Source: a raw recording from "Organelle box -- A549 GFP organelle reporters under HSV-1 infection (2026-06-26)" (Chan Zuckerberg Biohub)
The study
Live A549 human lung adenocarcinoma cells, each well carrying one GFP-tagged organelle marker, were left uninfected or given mCherry-tagged herpes simplex virus 1 (HSV-1) at MOI 3 and filmed on a spinning-disk confocal.

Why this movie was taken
It is one of 32 infected fields (wells B2, C2) filmed with the H2BC21 marker, alongside 9 uninfected fields (well A2); it comes from well C2. It was not chosen for what it shows and may be uneventful. Four panels show one field: top left, GFP-H2BC21 (chromatin), maximum projection that may not span the cells' whole depth; top right, label-free phase, one plane; bottom left, the virus's mCherry, which fills infected cells, one plane; bottom right, Hoechst (DNA), one plane. Seven frames, at 0, 3, 6, 9, 12, 15 and 18 h after virus was added; 0.352 µm per pixel. Cells can move, divide or detach unseen between frames. Fluorescence is reduced in size, with gamma 0.7 and fixed contrast; the brightest parts can saturate. Bleaching, drift and focus are uncorrected. Fields of one well may overlap and are not independent replicates.

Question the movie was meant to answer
Do chromatin, DNA staining, cell shape and viral mCherry signal change over 18 h after HSV-1 is added, and if so when and in which cells?

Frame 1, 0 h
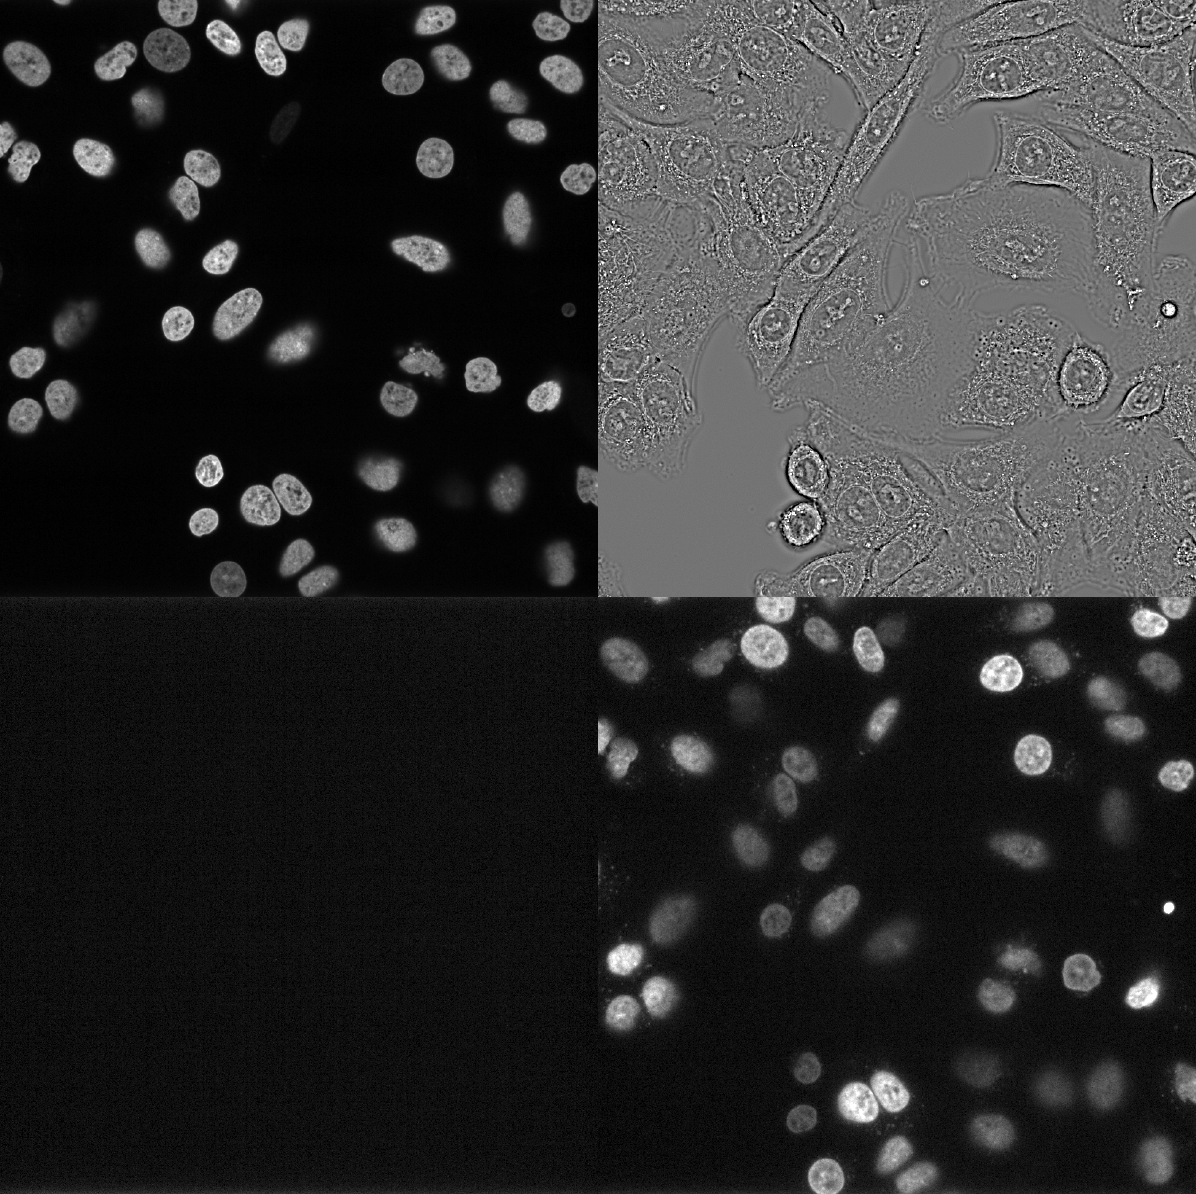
These A549 cells are epithelial-like lung carcinoma cells that spread into a patchy sheet, their nuclei packed with DNA wound on histones. GFP-H2BC21 is a core histone H2B built into nucleosomes, so it reports where host chromatin lies, while Hoechst reports DNA directly. HSV-1 is known to deliver its genome through nuclear pores, express genes in waves and build replication compartments inside the nucleus, often pushing host chromatin to the rim. The experiment asks whether and when that happens here, with mCherry marking cells that express viral genes.

At 0 h the population looks like a baseline. No cell shows mCherry above background, as expected before viral genes can be expressed. Most nuclei are smooth ovals with finely textured chromatin and dark holes, many probably nucleoli, and most cells are flat and attached beside cell-free gaps. Two small, rounded neighbours with small, Hoechst-dim nuclei are probably recent daughters. Some irregularity precedes any viral effect: one flat cell has a ragged nucleus with scattered chromatin fragments, perhaps from faulty division, and a tiny, intensely Hoechst-stained body is probably a dead-cell remnant. H2B and Hoechst brightness do not match between nuclei, so expression, dye uptake and focal depth probably vary, and each nucleus is best compared with itself.

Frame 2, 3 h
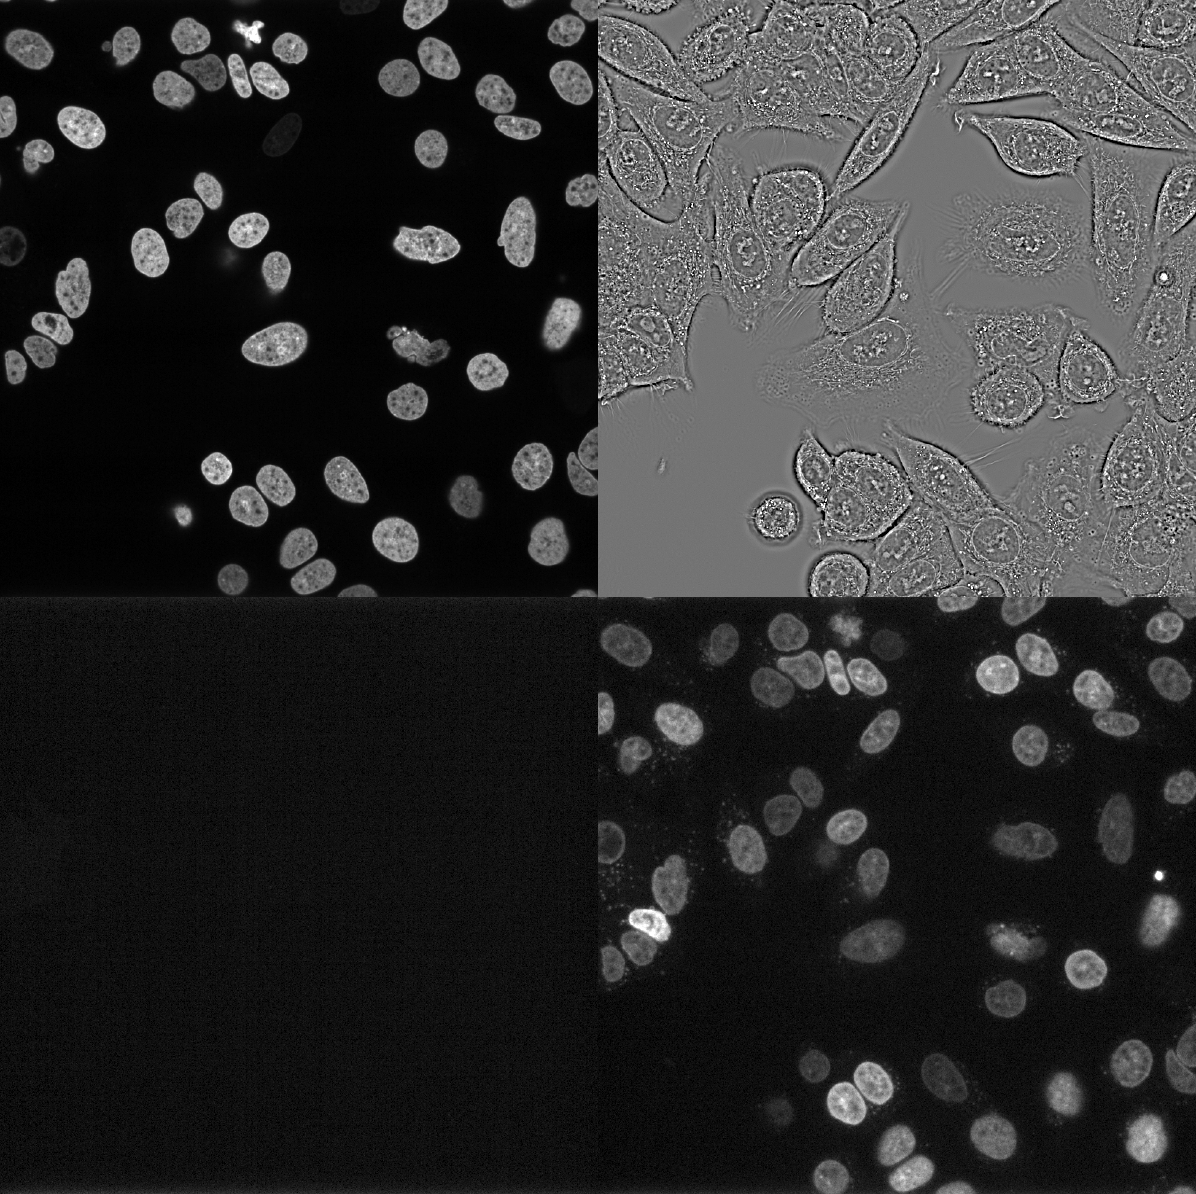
At 3 h infection already shows in one cell, while the rest of the population looks untouched by viral takeover. A spread cell cut by the left edge glows faintly with mCherry across its body, so it has begun making reporter. The nucleus within it has opened dark pockets behind a brighter rim, in both H2B and Hoechst, as expected if replication compartments are already pushing chromatin outward. In Vero cells, enlarged compartments form at around 4 h (PMC6832731), so this is early but plausible. The other nuclei stay filled. Their dark holes look crisper, but many were blurred at 0 h, so better focus probably explains that.

The sheet has loosened: several cells have drawn in, leaving fine retraction fibres and wider gaps. Uninfected fields kept spreading over the same hours, so an early virus effect is likelier than ordinary migration, though handling of the inoculum is not excluded. Near the top, one cell's chromatin has condensed into a bright, irregular mass, probably mitosis, though a dying nucleus is possible. Of the suspected daughters, one has apparently spread while the other stays round with a smaller, blurred H2B signal, so it may be failing or lifting out of focus. The ragged nucleus persists, now lobed.

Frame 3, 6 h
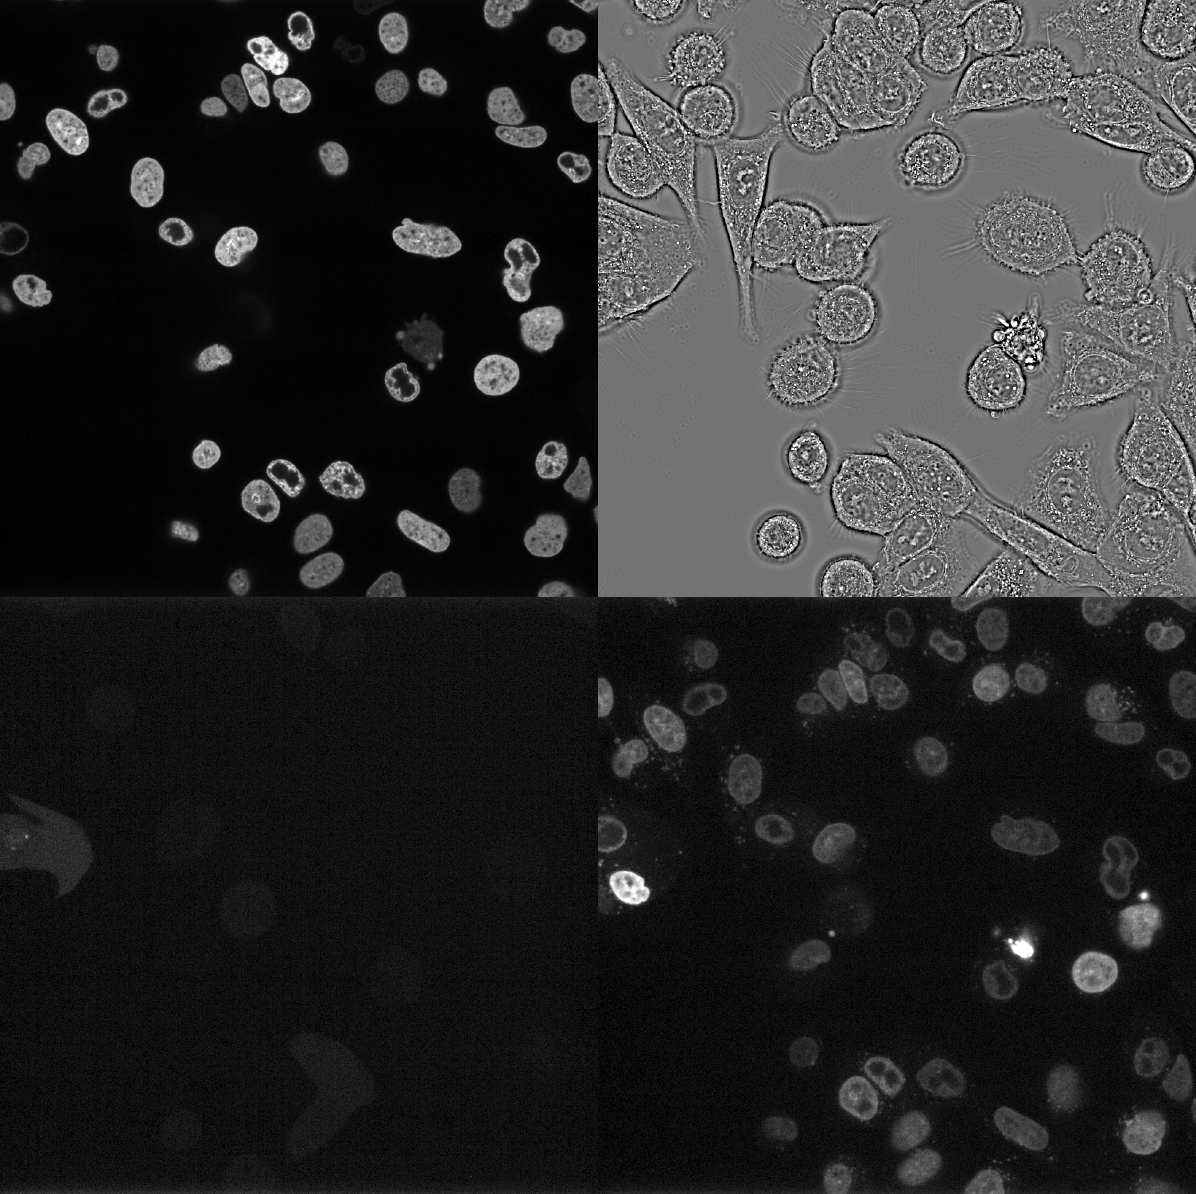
Viral takeover has spread from a single cell to many, and it shows first in the nucleus. Many nuclei that were evenly filled at 3 h have large central hollows, with H2B and Hoechst pushed together to the rim. Host chromatin itself has therefore been displaced, rather than H2B simply being lost; the hollows are probably viral replication compartments, whose DNA may be too sparse to stain strongly. The brightest mCherry cell, spread at the left edge, now has a ring-like nucleus, and several faintly positive rounded cells also have hollowed nuclei. A dimmer bent cell appears to hold two nuclei, one beginning to hollow and one still filled. In the lower cluster, two neighbouring nuclei are hollowed with no detectable mCherry, so chromatin clearing can precede visible reporter. Other nuclei remain evenly textured, so infection is unsynchronised, perhaps reflecting genome dose or cell state.

Many cells have rounded up with spiky retraction fibres, in line with virus-driven loss of adhesion. The cell with the ragged nucleus has collapsed into blebs, with faint H2B and intensely Hoechst-stained debris. It is probably dying by apoptosis, but its earlier damage makes a viral cause uncertain. A bright, lobed, hollowed nucleus now lies beside the site of the condensed mass; that cell may have left mitosis without completing division, though the link is a guess.

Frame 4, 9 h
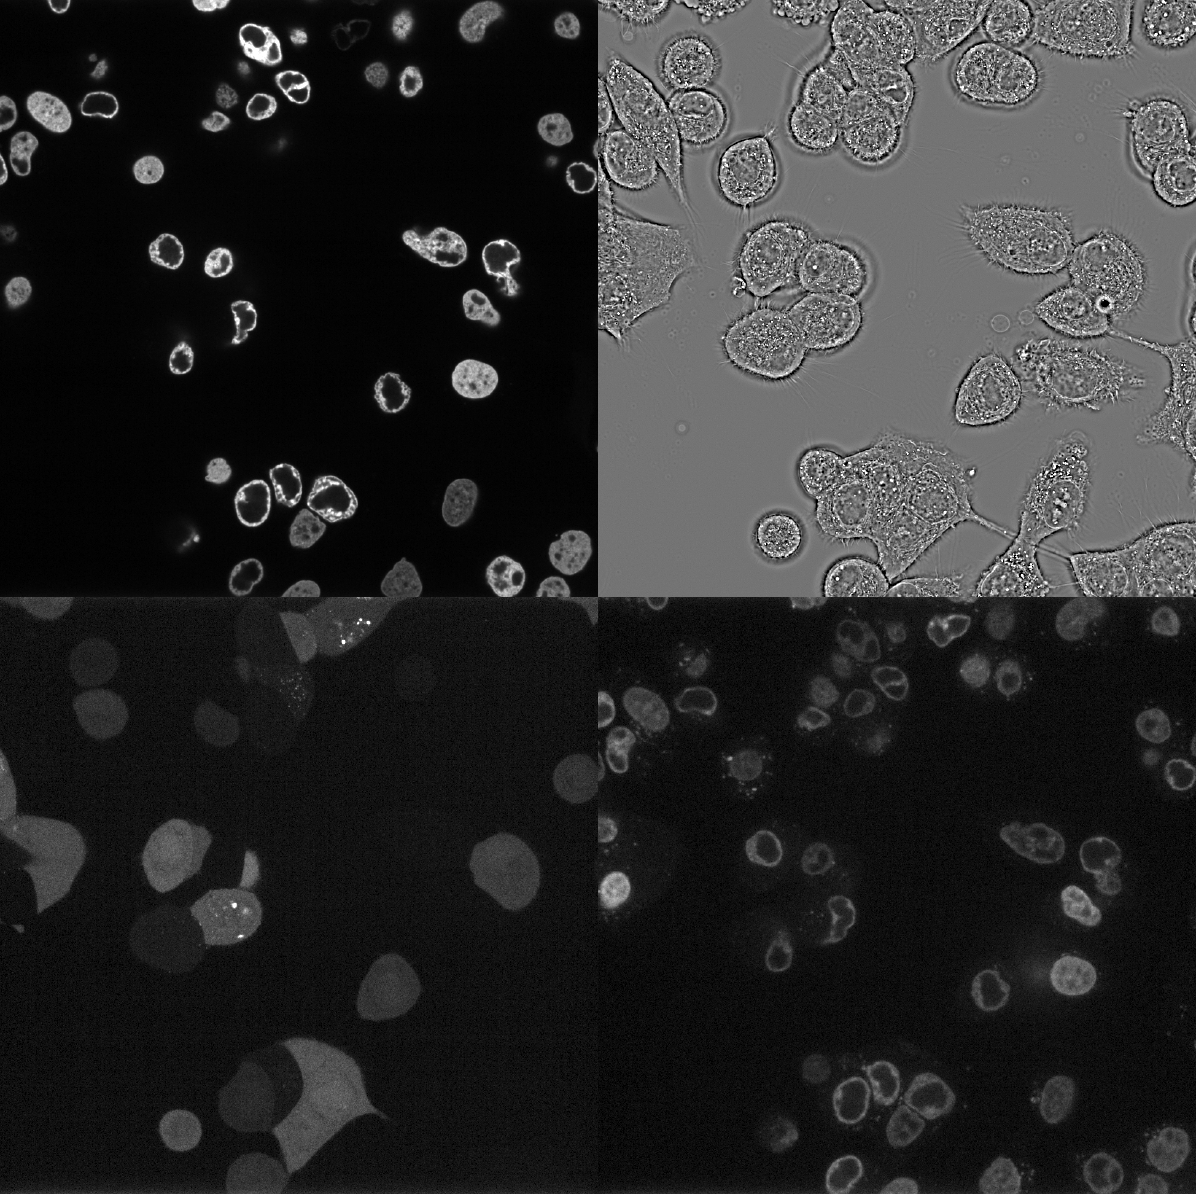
Infection has moved into a phase of strong viral gene expression and expanding nuclear compartments. In three neighbouring nuclei of the lower cluster, the partial hollows seen at 6 h have become single large cavities, leaving H2B as a bright, clumpy shell. Replication compartments have probably grown and merged, and Hoechst marks the same rim. Other nuclei, including an elongated one toward the right, are only partly cleared.

Many more cells now make detectable mCherry, yet its level does not track hollowing: some dim cells have fully ring-like nuclei, while the partly cleared elongated nucleus lies in a cell whose mCherry is only just above background. Nuclear remodelling therefore probably precedes strong reporter accumulation in some cells. Several evenly textured nuclei still lack mCherry, so those cells may be uninfected or slower.

Rounded cells have gathered into tight groups, but sharp mCherry steps between neighbours argue against widespread fusion. The blebbed cell has left its place, but a broad, blurred Hoechst glow close by suggests its debris has lifted and is floating above the focal plane.

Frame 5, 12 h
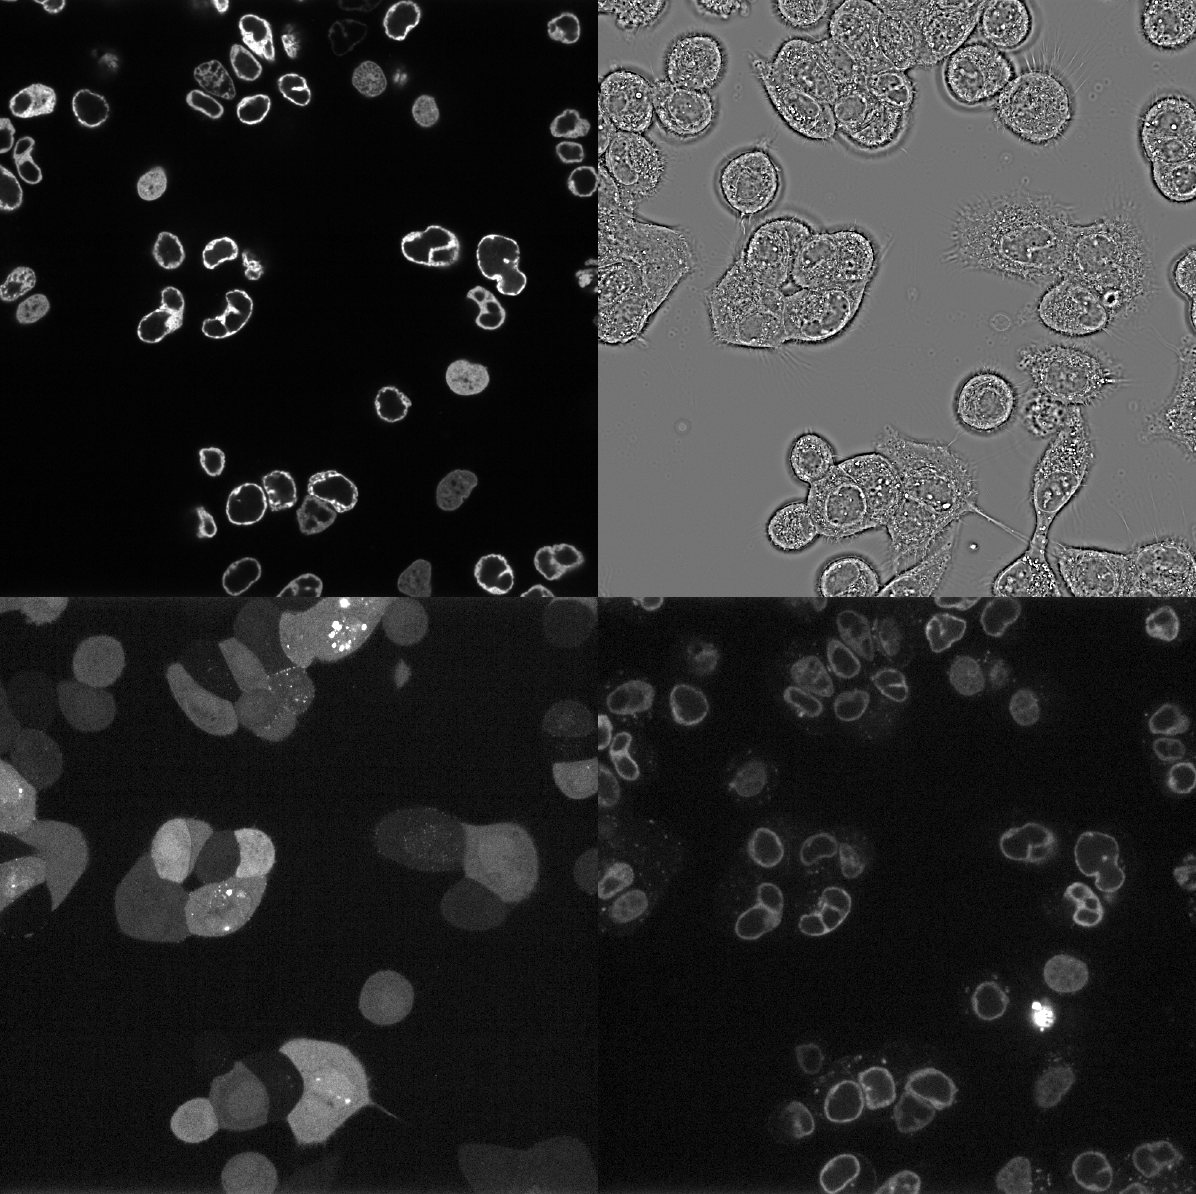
Infection is now reaching slower cells while early-infected ones accumulate more viral reporter. The elongated nucleus toward the right, only partly cleared at 9 h, now has large cavities with H2B at the rim and in a fold across it, and its mCherry has risen from barely detectable to dim but clear. In a neighbour below, small rounded pockets already present at 9 h have widened into several septated hollows as its mCherry became clear, its Hoechst changing in step. A small cell beside the lower cluster went from a filled nucleus to a clear ring with mCherry only just above background, which supports hollowing before strong reporter. The septa are probably host chromatin squeezed between growing replication compartments.

mCherry puncta have enlarged in the bright cell at the top, perhaps as aggregates or lysosomal accumulations. Sharp steps in mCherry across the tightly packed central cluster still argue against fusion.

Some nuclei remain evenly textured without mCherry, including one in a rounded cell, so rounding alone does not identify infection. An intensely Hoechst-stained, fragmented body without clear H2B or mCherry is probably a dead cell; it is probably the earlier blebbed cell settling back, since an out-of-focus Hoechst glow hung close by at 9 h.

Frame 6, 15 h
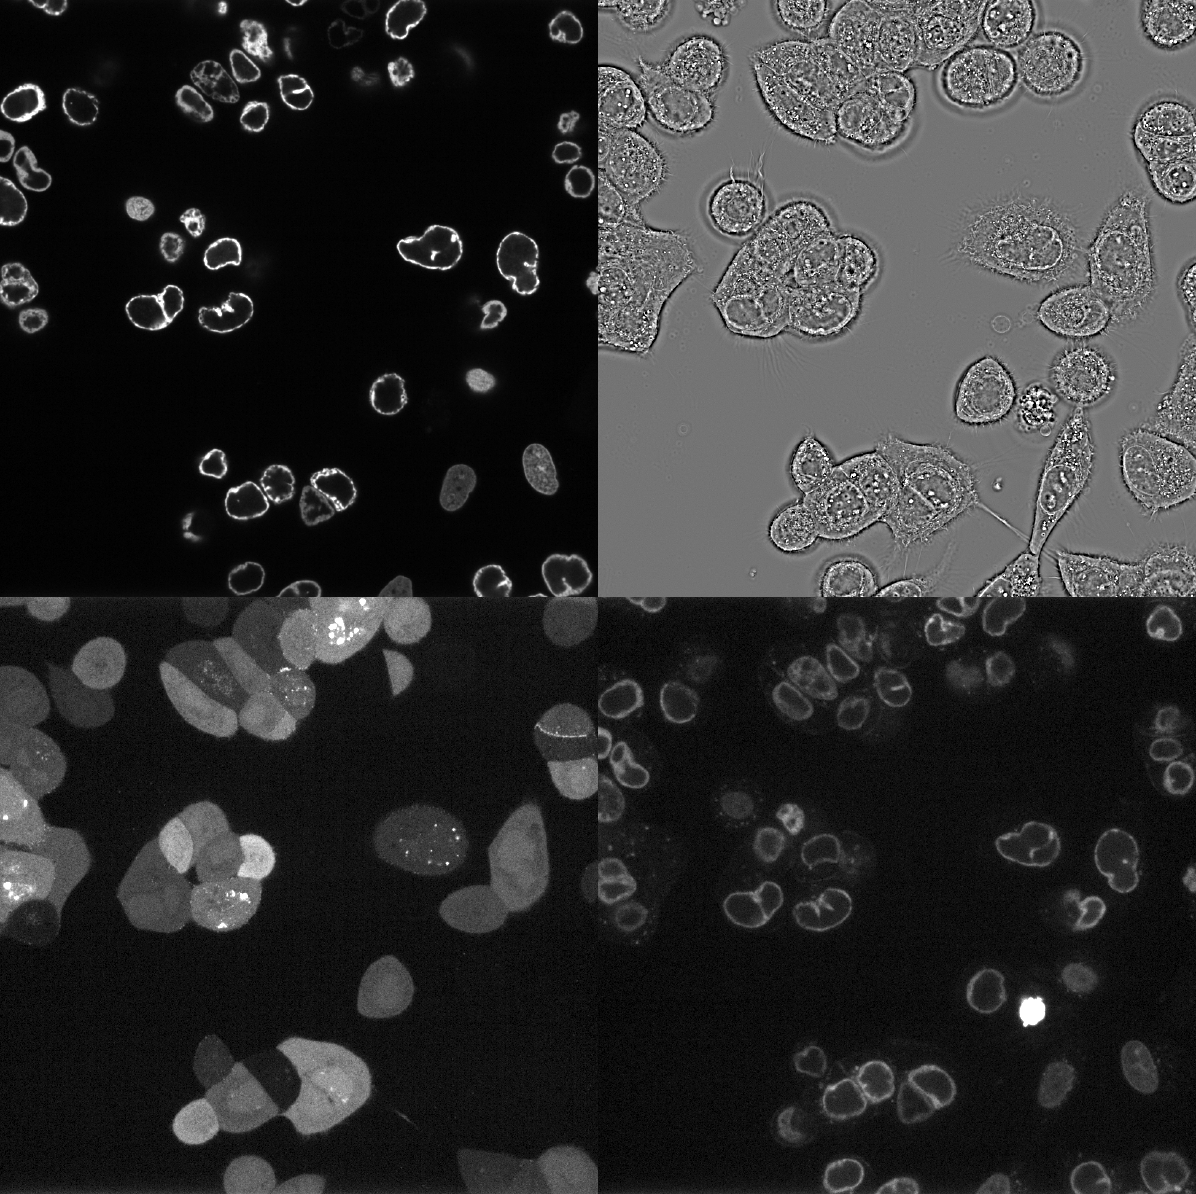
Replication compartments are probably still growing and merging, while viral reporter builds up in slower cells. In the nucleus toward the right that was divided by a chromatin fold at 12 h, the fold has shrunk to a short spur, leaving a larger cavity ringed by H2B and Hoechst. Its cell's fine mCherry specks have given way to fewer, brighter puncta, probably aggregates or vesicular accumulations. A mottled nucleus in the top cluster has opened further as its cell became clearly mCherry-positive.

Reporter output remains uneven: one lower-cluster cell stays very dim despite its long-hollowed nucleus. A bright mCherry line now marks a contact between two cells near the right edge. It could be viral material gathered at the junction, but overlapping membranes might also produce it.

Several mCherry-negative cells keep textured chromatin. One has rounded up without hollowing, so rounding may reflect stress rather than productive infection. The Hoechst-bright dead body persists, and widespread lysis is still not evident.

